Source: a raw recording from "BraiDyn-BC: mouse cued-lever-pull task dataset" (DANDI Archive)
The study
The collection pairs wide-field calcium imaging of mouse neocortex with behavioural measurements in 25 mice over 15 sessions of learning to pull a lever with the right forelimb after a tone for water.

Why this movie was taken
It is one routine excerpt, not chosen for its content: training day 5, awake head-fixed male VG1-GC#116 (VGluT1-Cre::Ai162, 108 days old). Excitatory neurons express GCaMP6s, imaged through the intact skull as population activity, not single cells. Olfactory bulbs top, visual cortex bottom, left hemisphere left. Left panel: blue-excited fluorescence, fixed contrast. Right panel: blue minus violet dF/F (reduces blood-flow signal; some remains on vessels), against each pixel's 25th percentile in the clip, -4.5% (black) to +21.9% (white). 199 frames, 0-59.4 s, about 0.3 s each (9 raw frames averaged), so faster changes are blurred; no spatial scale. Tones (0.2 s): 8.8, 48.8 s (successful pull; water 9.4, 49.5 s); 3.9, 24.3, 43.9 s (pull too short); 19.9 s (missed). Lever pulls, some outside trials, include 9.3-12.5, 15.6-16.5, 30.5-31.7, 35.2-37.2 and 49.4-54.4 s. Licks and body movement were also logged.

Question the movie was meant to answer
How, if at all, does activity across dorsal cortex relate to tones, pulls, licking, water and body movement?

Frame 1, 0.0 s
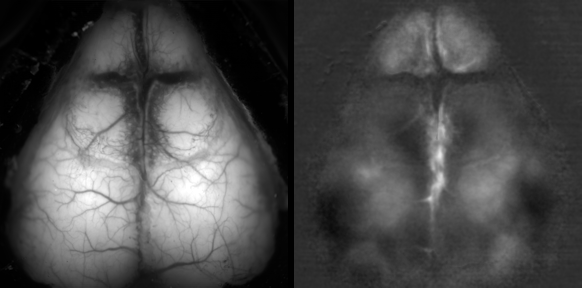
The dorsal cortex works as a set of linked territories: frontal motor areas plan and drive forelimb and licking movements, somatosensory areas behind and lateral to them receive touch and body-position signals, and retrosplenial and visual areas lie further back. Excitatory neurons here carry GCaMP6s, which brightens when spiking raises intracellular calcium. Each pixel pools many cells and their processes, and the sensor's slow decay outlasts the spikes. In other work, movement and arousal recruit much of this sheet at once, so the test is whether tone, right-forelimb pull, licking and water can be told apart, with a left-hemisphere bias as one possible sign of limb control.

At this moment, well before the first tone at 3.9 s, a short untriggered lever pull is logged (0.0-0.5 s) and the cortex is already unevenly active. Calcium signal stands about 7-8% above its low reference in roughly mirror-image central-to-parietal patches, probably trunk and limb somatosensory cortex with adjoining parietal areas, and more weakly in posterior, probably visual, cortex, mostly on the right. Both olfactory bulbs are also raised, perhaps with breathing or sniffing. Frontal cortex is only slightly raised, and lateral patches sit near reference. This bilateral pattern fits limb movement and posture, though spontaneous activity is possible. The strongest signal, about 11%, follows the superior sagittal sinus, so it is probably residual blood-flow signal rather than neuronal firing.

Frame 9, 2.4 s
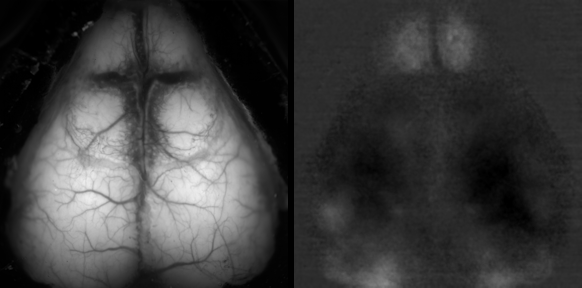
Excitatory populations across dorsal cortex go through one bilateral burst in the second after a short untriggered lever pull (0.0-0.5 s), then fall quiet, all before any tone. Calcium signal in the mirror-image limb/trunk and parietal patches grows to about 10% and spreads toward lateral somatosensory cortex, peaking near 0.9-1.2 s. Central cortex then collapses by 2.1 s to below the low reference, most deeply in the right hemisphere. Limb feedback and posture during the pull are plausible drivers, blurred by the slow sensor, but shared thalamic, callosal or arousal-related drive could produce the same near-synchrony. The trough probably reflects reduced firing as GCaMP6s clears, though an incompletely corrected blood-volume change could deepen it.

The regions do not move as one. The olfactory bulbs peak with cortex around 0.9-1.2 s but stay raised at 2.4 s, perhaps from sniffing, while posterior, probably visual, patches and a small left posterolateral patch remain active.

The midline sinus signal falls by more than half between 0.3 and 0.9 s, as the pull ends and while cortex is still brightening. That supports a non-neuronal source, such as a movement-linked change in blood volume or a slight brain movement.

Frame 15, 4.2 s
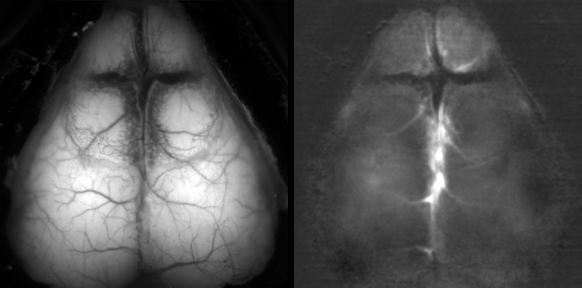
Before the tone, excitatory populations hand activity between regions while the limb/trunk and parietal territory stays quiet. Paired frontal, probably secondary motor, patches brighten briefly at 2.7 s. A left posterolateral patch, possibly whisker somatosensory cortex, and right posterior cortex are raised around 3.3 s. The silent zone shrinks from 3.3 s, and the olfactory bulbs dim, left first.

Around the 3.9 s tone the state changes. The mouse pulls from 3.9 s, too briefly for reward, and licks from 4.0 s. By 4.2 s the cortical trough has filled across both hemispheres, with left central cortex at about twice the right (6 against 3%). That bias fits a right-forelimb command or feedback, but licking, arousal, sound and posture change at almost the same moment, and one frame cannot separate them.

The sinus and its draining veins brighten far more than cortex, to about 17%, starting in the tone frame. The vessel pattern shifts sideways by less than a tenth of a pixel, too little to produce this flare, so reduced blood volume in the sinus or a slight vertical brain movement during licking and pulling is more likely. Either could inflate the modest cortical rise.

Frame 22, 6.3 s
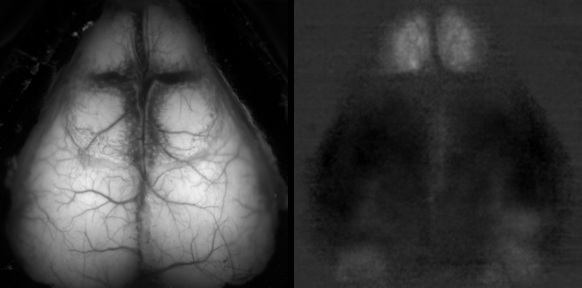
Excitatory populations mount a real cortical burst after the tone, during a lick bout (4.0-4.7 s) and a too-short pull (3.9-4.8 s), and it starts lopsided. Calcium signal rises first and most strongly in left central cortex, probably forelimb sensorimotor, to about 13% against 9% on the right at 4.8 s. The right limb/trunk-parietal territory joins from 4.5 s and is the broader, stronger side by 5.4 s. A left lead fits right-forelimb use and its sensory feedback, but tongue and face movement overlap it in time; the later bilateral spread suggests posture or arousal. The diffuse signal persists after the sinus and vessel edges fade between 4.8 and 5.4 s, so the rise doubted at 4.2 s was probably neuronal at least in part.

The olfactory bulbs brighten abruptly by 5.4 s, within a second of the last lick, perhaps as sniffing resumes, and are still raised as cortex falls below reference by 6.3 s. Posterior, probably visual, patches also outlast the collapse. The opening burst, which followed a lever pull without a tone, ended the same way, so this later phase may be the common aftermath of a movement bout rather than a tone-specific response.

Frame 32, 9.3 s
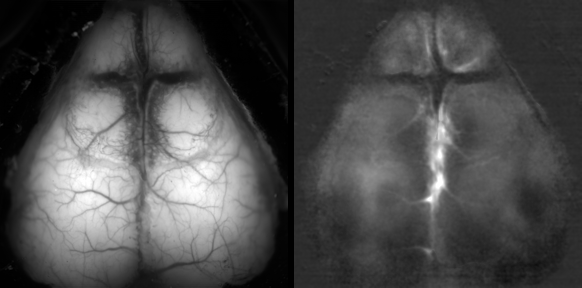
Before the next tone, excitatory populations fire in the complement of the earlier burst, starting at the back. At 6.6 s posterior, probably visual, cortex bursts to about 13% on the right and 5% on the left; by 6.9 s this has nearly halved while frontal motor, midline (probably retrosplenial) and lateral areas brighten. Mirror-image oblique bands of probable limb/trunk somatosensory cortex stay dark throughout. Because the regions split this way, a single uniform arousal signal cannot explain it. No pull or lick is logged, but the brain shifts very slightly in the burst frame, so a small unlogged movement with changed visual input is possible, as is internally generated activity. The burst fades by 7.2 s, a broad trough follows at 7.5-7.8 s, and weak central cortex activity returns at 8.1-8.4 s. The olfactory bulbs are dim while cortex is active and bright again at 8.4-8.7 s.

Cortex is nearly quiet at 8.7 s. After the 8.8 s tone the mouse licks from 9.0 s and pulls from 9.3 s, when cortex rises bilaterally, left central at about twice the right (8 against 4%). Both post-tone left leads so far accompany licking as well as a right-forelimb pull, so neither can be singled out. The sinus flares from 9.0 s, with the first licks. Water arrives at 9.4 s, so reward did not start the licking or this rise.

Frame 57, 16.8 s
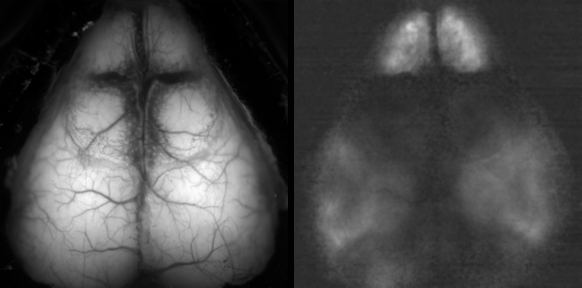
Excitatory cortex carries the rewarded pull as a widespread bilateral state that begins left-led. Left central cortex peaks at 9.6 s (about 12 against 8%) and both frontal motor territories at 9.9 s, within the first second of licking (9.0-11.6 s); by 10.5 s the left bias is gone. By 11.7 s, as licking ends but pulling continues, the signal has narrowed to mirror-image limb/trunk-parietal patches, which fits limb feedback or posture better than licking. After the pull ends at 12.5 s these patches fade, leaving lateral bands, probably whisker or face somatosensory cortex, at 14.4 s.

These bands strengthen to 7-8%, the right ahead by 15.3 s, before the untriggered pull at 15.6 s, so they cannot begin as its feedback. Parietal and posterolateral areas then rise on both sides, more broadly on the right. This pull comes without tone, licking or water and has no left bias, so right-forelimb use alone does not reliably produce one.

The sinus stays bright through the lick bout, falling from about 17 to 9%, whereas the lickless pull brings only a brief flare of about 5% at its onset. The olfactory bulbs peak at 12.0 s, just after the last lick, and again at 16.5 s as the second pull ends; sniffing is plausible, and the second rise needs neither water nor licking.

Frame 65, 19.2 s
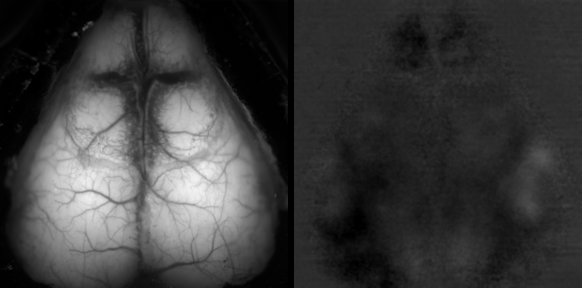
Excitatory cortex leaves the pull-related state abruptly, then produces a weaker, regionally split wave with no tone or listed pull. The lateral-parietal signal holds to 17.1 s and has largely collapsed by 17.7 s. A smaller rise follows by 18.3 s in both frontal motor territories and in lateral patches, probably whisker or face somatosensory cortex. The left lateral patch leads at 18.0-18.3 s; the right is stronger by 18.9 s and is almost the only active area at 19.2 s. Such a shift would fit uneven whisker or facial movement, or internally generated activity. Posterolateral cortex meanwhile sinks below reference as small medial posterior patches, probably visual, briefly brighten.

The olfactory bulbs fall with the first collapse, left before right, and stay low through the second wave, so they share the pull-associated state but not every cortical rise. Because the bulbs undershoot so quickly, reduced firing may be compounded by residual blood-flow signal. Cortex is mostly quiet shortly before the 19.9 s tone.

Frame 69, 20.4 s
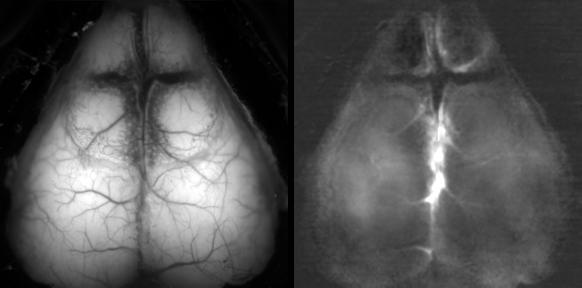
Excitatory cortex responds after the 19.9 s tone even though the mouse makes no pull in time, so a pull is not needed for this recruitment. Beforehand, the right lateral activity fades and a small left posterolateral patch, possibly whisker somatosensory cortex, brightens briefly while most of the sheet stays low. The mouse licks at 20.1-20.6 s, so it did answer the tone, with the tongue if not the lever. By 20.1 s the trough begins to fill on both sides, and by 20.4 s left central-to-parietal cortex, probably forelimb and adjoining somatosensory areas, is clearly stronger than the right (about 9 against 6%).

This third post-tone left lead is the first without a logged pull, so it is not a signature of pulling. Licking has accompanied all three, which makes tongue and face movement, or the posture that goes with it, as good a candidate as an incomplete limb movement; a learned response to the tone or sound alone is also possible.

The sinus and skull edges flare with the first licks, by 20.1 s, reaching about 18% at 20.4 s, so the flare needs no pull. Blood-volume change or slight brain movement may inflate the global rise, but the diffuse left patch ignores vessel outlines, favouring a neuronal contribution. The left olfactory bulb's core stays low, so the bulbs do not clearly join in.

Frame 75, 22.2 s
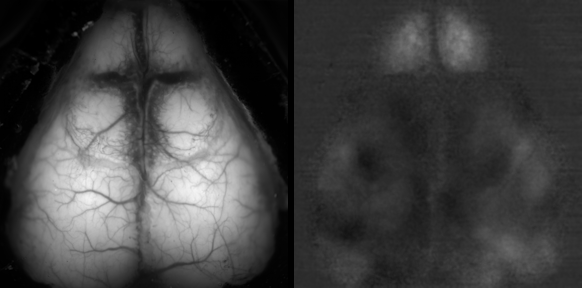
Excitatory cortex runs through nearly the same sequence after this missed tone as after the 3.9 s tone, with similar timing. Calcium signal in left central-to-parietal cortex leads to a peak near 21.0 s, about 1.1 s after the tone. The right territory matches or exceeds it by 21.3 s, and both are largely spent by 22.2 s. The sinus has fallen to a third of its peak by 21.0 s while cortex is strongest, so much of this rise is probably neuronal.

The two trials share the tone and a lick bout of about half a second (20.1-20.6 s here) but not the pull, so the sequence does not need a lever movement. The tone may start it through sound or arousal, or the licking and the posture that goes with it may carry it; these trials cannot separate the two.

Lateral patches, possibly whisker somatosensory cortex, darken from 21.3 s within the active zone, and paired posterolateral, probably visual, patches brighten at 21.9 s, so the burst ends region by region. Both olfactory bulbs dip at 20.7 s, then brighten by 21.3 s, within a second of the last lick, and outlast cortex, perhaps reflecting breathing that changes during licking and sniffing that resumes after it.

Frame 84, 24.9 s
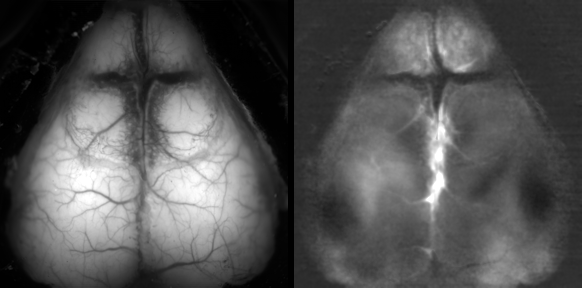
Excitatory populations in posterior, probably visual, cortex fire a strong bilateral burst before the 24.3 s tone, and the widespread post-tone state then replaces it. Limb/trunk somatosensory bands sink to the bottom of the scale from 23.1 s and stay dark as visual territories rise from 23.4 s to a strong signal at 24.0 s, about 20% on the right and 11% on the left, with weaker strips beside the midline, probably retrosplenial and medial motor. This resembles the complementary pattern at 6.6-6.9 s, but it comes about 4 s rather than 3 s after the preceding tone, so tone-locking is uncertain. No pull or lick is logged. The brain shifts slightly in the burst frame, as at 6.6 s, far too little to create the signal, so a small unlogged movement or changed visual input is possible alongside internally generated activity.

The burst is already fading at 24.3 s, and by 24.6 s, as licking starts (24.5 s), about a third remains. The bulbs brighten and the sinus flares. By 24.9 s left central cortex leads strongly (about 11 against 3%), just as the pull begins at 25.0 s: the fourth post-tone left bias, and the fourth to come during licking. It is therefore hard to assign to tone, tongue or limb.

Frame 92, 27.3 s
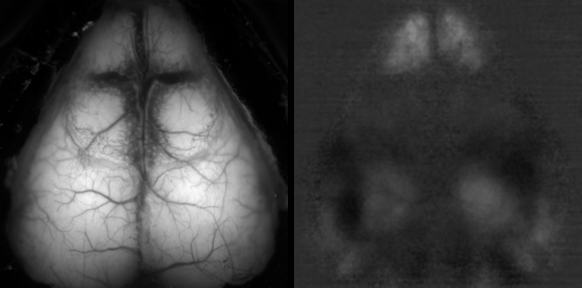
Excitatory populations run the same left-to-right sequence after this too-short trial as after the 3.9 s and missed 19.9 s tones, so the sequence does not depend on pull outcome. Left central cortex, probably forelimb sensorimotor, is strongest at 25.2 s, about 0.9 s after the tone and nearly three times the right (16 against 6%), the largest left bias so far. It overlaps both licking (24.5-25.2 s) and the pull (25.0-25.7 s). The right limb/trunk-parietal territory rises by 25.8 s and leads from 26.1 s, after both have stopped, so posture or a longer-lasting internal sequence is a better guess for this phase. The left signal outlasts the sinus flare, favouring neuronal activity over blood-volume change or brain movement.

Activity narrows as it fades: frontal motor areas drop out by 27.0 s, while the right parietal patch remains active at 27.3 s, 3 s after the tone and later than in those trials. Lateral patches, possibly whisker somatosensory, stay dark on the left throughout, so recruitment is selective. Posterolateral patches rise late, around 26.4-27.0 s. The bulbs dim only slightly at 25.2 s, so the earlier dip is not a fixed part of the response; they peak at 25.8 s, again soon after the last lick, perhaps with sniffing.

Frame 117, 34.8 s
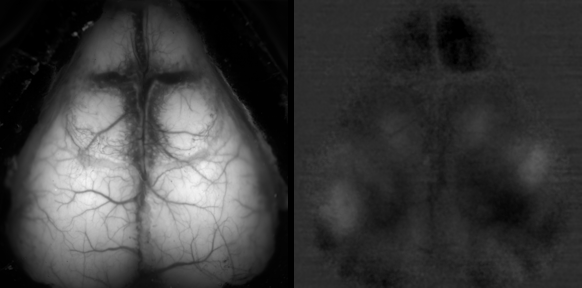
Excitatory cortex revisits its limb/trunk-parietal state twice, each time with an untriggered, lickless pull, then hands activity to frontal and lateral territories. After a brief pull at 27.9 s, both parietal patches strengthen by 28.2 s to about 5-6%, more broadly on the left, and are weak again by 29.1 s. During the next pull (30.5-31.7 s) lateral-parietal populations rise bilaterally by 30.6-30.9 s, strongest in right parietal cortex, without a left bias. The same limb can therefore go with either side leading. The sinus gives only a brief flare of about 4% at this pull's onset and is dark by 31.2 s, as with the lickless pull at 15.6 s, so the large, long flares go with licking rather than pulling.

By 33.0-33.6 s frontal motor and lateral bands replace the parietal patches, over 1 s after the pull; lateral activity followed the pull ending at 12.5 s similarly, perhaps reflecting whisker or facial movement. Paired frontal patches persist faintly at 34.8 s, so preparation for the 35.2 s pull is possible but unproven.

The olfactory bulbs sink to the bottom of the scale at 32.4-34.2 s, even as frontal-lateral cortex rises. Altered breathing and residual blood-flow signal could both contribute.

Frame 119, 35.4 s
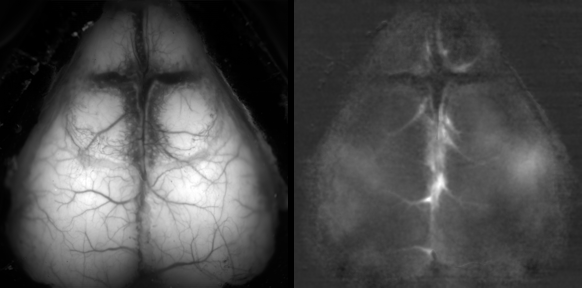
Excitatory cortex enters the next untriggered pull with right lateral populations leading, the side ipsilateral to the working limb. This patch, probably whisker or face somatosensory cortex, was already up at 34.8 s and strengthens by 35.1 s, as its left posterolateral counterpart fades. It precedes both the 35.2 s pull and the licking from 35.5 s, so it cannot begin as feedback from either; whisker, facial or postural movement before the pull is more plausible. The 15.6 s pull also started with right lateral activity. The frontal patches become more diffuse rather than ramping up, which weakens the preparation idea, while paired strips beside the posterior midline, probably retrosplenial, brighten slightly.

By 35.4 s the parietal trough has largely filled and both lateral territories are raised, but the sinus and its tributaries flare alongside skull edges as licking begins. Blood-volume change or slight brain movement probably inflates this global rise; the diffuse right patch, already active before the flare, remains credible. The olfactory bulbs leave most of their deep trough in the same step, so an imaging effect and renewed sniffing are hard to separate.

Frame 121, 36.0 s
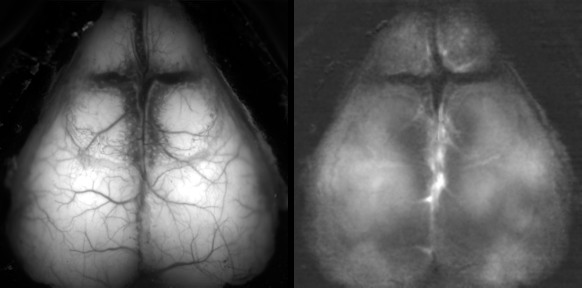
Excitatory cortex shifts from right lateral leadership to a broad bilateral state with a clear left bias, about 0.8 s into a pull that no tone triggered and half a second into licking (35.5-36.5 s). At 35.7 s frontal, lateral and parietal populations rise on both sides, with the right lateral patch still strongest. By 36.0 s left central-to-parietal cortex, probably forelimb sensorimotor and adjoining limb areas, is the strongest and widest (about 15 against 11%), while right activity stays split between lateral and parietal patches. Sound is therefore not required for a left bias. Right-forelimb command or feedback could drive it, but the lickless pulls at 15.6 and 30.5 s lacked one, whereas every lick bout so far has had one, so tongue and face movement, or licking combined with pulling, is the closer match.

The cortical signal grows as the fine vessel streaks fade, favouring neuronal activity over motion, although the sinus stays bright. Recruitment is selective: medial frontal strips and medial posterior, probably retrosplenial, cortex stay lower, while paired posterior, probably visual, patches rise. The olfactory bulbs also brighten, consistent with renewed sniffing during movement.

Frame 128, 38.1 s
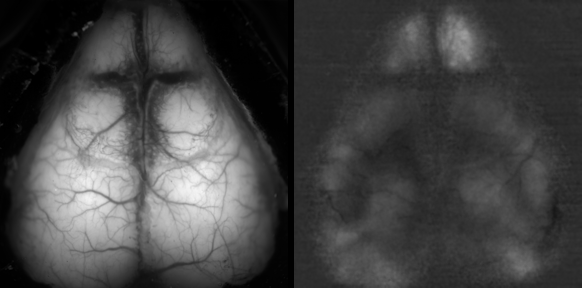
Excitatory cortex turns the broad limb-dominated state into a focused lateral and frontal burst late in the pull, then shuts down. By 36.6 s, just as licking ends (35.5-36.5 s), a left far-lateral focus, probably face or mouth somatosensory cortex, reaches about 20%, the strongest lateral signal yet. A weaker mirror focus joins it, with an oblique frontal motor band that is slightly stronger on the left. Mouth and facial movement is plausible, but the earlier lick bouts raised lateral cortex to less than half as much, so licking alone does not set its size; a stronger or different face, limb or body movement may have joined in. The foci outlast the sinus flare, which is largely gone by 37.2 s, so firing is the better explanation.

At 37.2-37.5 s active rims surround a quieter posterolateral core on both sides, probably whisker cortex. The brighter lateral foci I earlier called whisker or face are therefore more likely face.

After the pull ends at 37.2 s, cortex fades to near reference by 38.1 s, with left medial central cortex lowest. Dark vessels suggest that blood flow contributes to this trough. The olfactory bulbs peak around 36.9-37.2 s, soon after the last lick, and outlast cortex, the left falling first, perhaps with sniffing.

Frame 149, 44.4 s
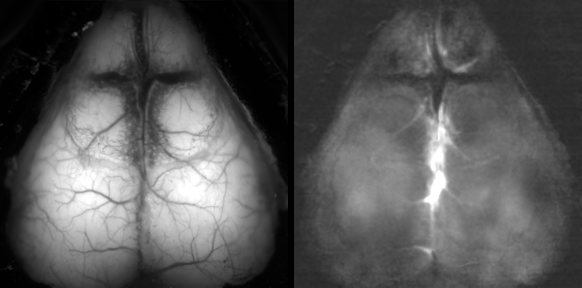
Excitatory populations pass activity between territories during a long tone-free, lick-free stretch, then return to the post-tone state. Lateral and posterolateral cortex drops below reference by 39.0 s. Frontal motor areas rise bilaterally from 39.3-39.6 s, joined by lateral, probably face, areas by 40.2 s, when a brief untriggered pull is logged; the frontal rise leads it by over half a second, so motor preparation or facial movement is possible. Both olfactory bulbs sink with it, the same pairing as at 32.4-33.6 s, perhaps altered breathing. Right parietal cortex follows the pull at 40.5-40.8 s.

At 41.4 s posterior, probably visual, cortex bursts again, this time mostly on the left (about 18 against 7%). It has no sinus flare and comes 17 s after the last tone, so visual bursts need not be tone-locked, and their side can switch. The brain again shifts slightly in the burst frame, so a small movement or changed visual input could accompany internal activity. By 43.2 s limb/trunk bands are dark while paired midline strips, probably retrosplenial and medial motor, and right posterior cortex rise, again the complementary pattern.

After the 43.9 s tone and the first licks (44.1 s), this trough has filled by 44.4 s, with left central cortex leading as the pull begins. All five tones so far show this bias, always with licking. Sinus and skull-edge flares mean blood volume or brain movement probably inflates the global rise.

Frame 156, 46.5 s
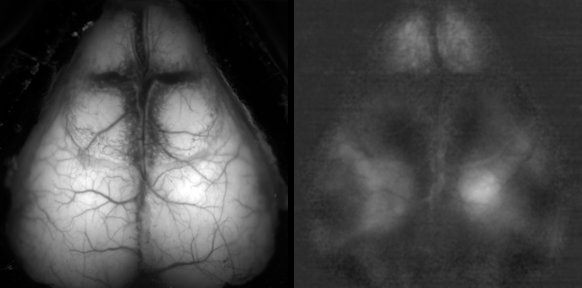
Excitatory cortex repeats the left-to-right post-tone sequence, now ending in a compact right parietal focus. Left central cortex is still ahead at 45.0 s, 1.1 s after the tone, while licking (44.1-45.1 s) and a too-short pull (44.5-45.4 s) are under way. By 45.6 s, with both finished, the right focus, probably hindlimb or trunk somatosensory cortex, clearly leads (about 19 against 13%), and it peaks near 45.9 s. This timing matches the earlier missed and too-short trials. A focus ipsilateral to the pulling limb is hard to explain as direct right-forelimb feedback; bracing or a left-sided postural shift is more plausible.

The sinus flare falls to about half by 45.3 s and lingers until 45.9 s, so it overlaps the focus, but the focus is one-sided and strengthens while the sinus fades, so firing probably dominates. Posterolateral cores, probably whisker cortex, stay darker inside active rims, the right from 44.7 s and the left more clearly by 45.9 s; medial frontal cortex is also low, so recruitment is selective.

Frontal and lateral activity collapses by 46.5 s, leaving the right focus strongest. The olfactory bulbs peak with it around 45.9 s, within a second of the last lick, perhaps with sniffing, then fade alongside cortex.

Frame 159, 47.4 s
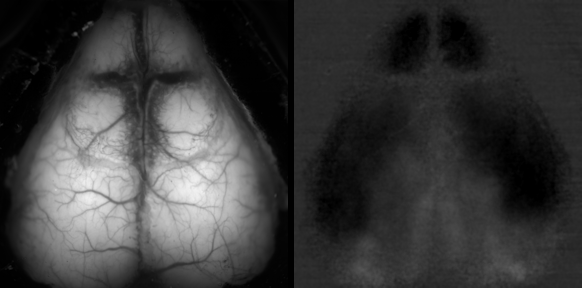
Excitatory populations drop out of the post-tone state and lateral cortex goes quiet, while posterior-medial territories rise slightly. The right parietal focus, probably hindlimb or trunk somatosensory cortex, outlasts its left counterpart at 46.8 s, is faint by 47.1 s and gone by 47.4 s. Frontal-to-lateral bands on both sides sink below reference, deepest on the right, as posterior, probably visual, patches and weak strips beside the midline, probably retrosplenial, come up. No tone or listed pull marks this switch, so it may be the internal end of the tone-linked episode. Visual cortex also became active about 3-4 s after the 3.9 and 19.9 s tones, but here lateral rather than limb/trunk cortex is most silent, so only part of the pattern recurs.

The olfactory bulbs go from raised to strongly suppressed within 0.9 s, perhaps as sniffing stops, with residual blood-flow signal possibly deepening the dip. Because lateral cortex falls with them, the earlier pairing of bulb troughs with frontal-lateral activation is not fixed.

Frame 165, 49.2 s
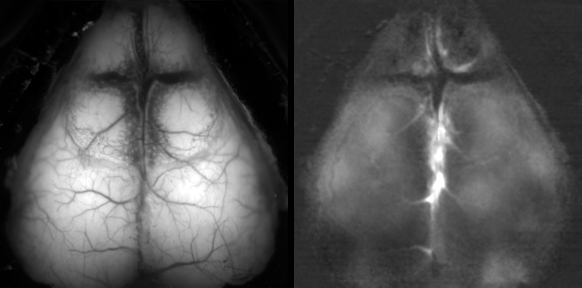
Frontal and lateral excitatory populations are already active before the 48.8 s tone, so this post-tone state builds on existing activity. The lateral trough begins lifting at 47.7 s, with a left oblique frontal-to-central strip and right parietal patch. By 48.6 s, paired frontal motor patches of similar strength and lateral foci, probably face somatosensory cortex, are up, while left parietal and medial posterior cortex dims. Spontaneous facial movement or motor preparation is possible, but cortex was nearly quiet before the successful 8.8 s trial, so this state is not needed for success.

After the tone and the first licks (49.0 s), the rise broadens by 49.2 s as the pull begins at 49.4 s. Left lateral cortex is ahead (about 8 against 5%) and left frontal cortex only slightly, but left and right central cortex are almost equal. The central left lead seen after the five earlier tones is therefore missing here, so it is not an obligatory response to tone, licking or the coming pull. Sinus and skull-edge flares again accompany the licking and probably inflate the global rise.

The olfactory bulbs are darkest at 47.7-48.3 s, then recover partly, perhaps with resumed sniffing. Right visual cortex stays raised.

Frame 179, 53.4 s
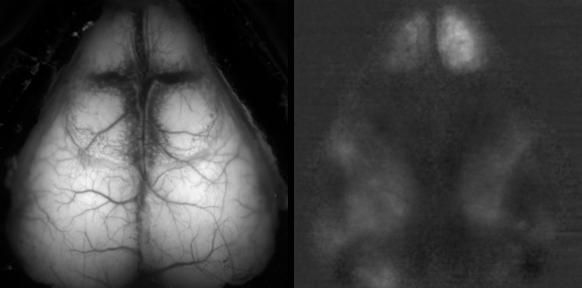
Excitatory cortex repeats the progression of the first rewarded pull, from broad recruitment to limb/trunk activity, but goes quieter while the pull bout is still logged. By 49.8 s, after water and during licking (49.0-51.0 s), frontal, lateral and parietal populations are raised on both sides while medial frontal cortex stays low; the right is slightly ahead rather than the left. Activity then concentrates in mirror-image parietal patches, with a compact right focus, probably limb somatosensory cortex, strongest around 51.3 s, just after licking ends. Bracing and limb feedback are the likelier sources at this stage. The patches outlast the sinus flare, nearly gone by 51.9 s, so firing probably dominates.

By 52.8 s most of this signal has collapsed, although the pull bout lasts until 54.4 s. The limb/trunk state therefore does not simply track lever use; these populations may respond more to movement changes, or adapt, and the mouse may also move less within the bout. Weak parietal patches and a left lateral, probably face, focus persist at 53.4 s as left posterior, probably visual, cortex rises.

The olfactory bulbs surge by 51.9 s and peak at 52.2 s, about a second after the last lick and well before the pull bout ends, and the left fades first; resumed sniffing is plausible.

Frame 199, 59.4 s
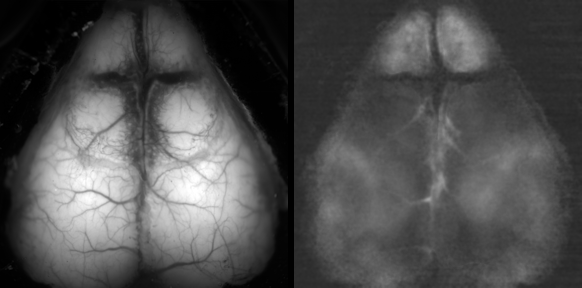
Excitatory cortex revives before the long pull bout ends at 54.4 s, so the lull was temporary. From 54.0 to 54.3 s activity spreads across both hemispheres, more on the left, with left posterior, probably visual, cortex strongest. After release, a right limb/trunk focus dominates from 54.9 s, weakens slightly, and is renewed at 55.8 s with a brief untriggered pull at 55.7 s; a left lateral, probably face, focus accompanies it, and both persist at 56.4 s. Limb/trunk firing thus occurs both after release and around a brief pull, and again favours the side ipsilateral to the working limb; postural adjustment could drive it.

By 57.3 s frontal, lateral and posterior populations replace this state while limb/trunk cortex dims and both bulbs darken, again pairing frontal-lateral activity with bulb suppression. Most cortex is below reference at 58.5 s, except small lateral and posterior foci.

From 58.8 s a last untriggered, lickless pull is logged, and by 59.4 s cortex and bulbs rise bilaterally without a left bias. A tone or licking is therefore not required for a widespread rise, but a movement is present. The sinus flares by only about 7%, so blood volume or slight brain movement may inflate the rise less than in the lick bouts.

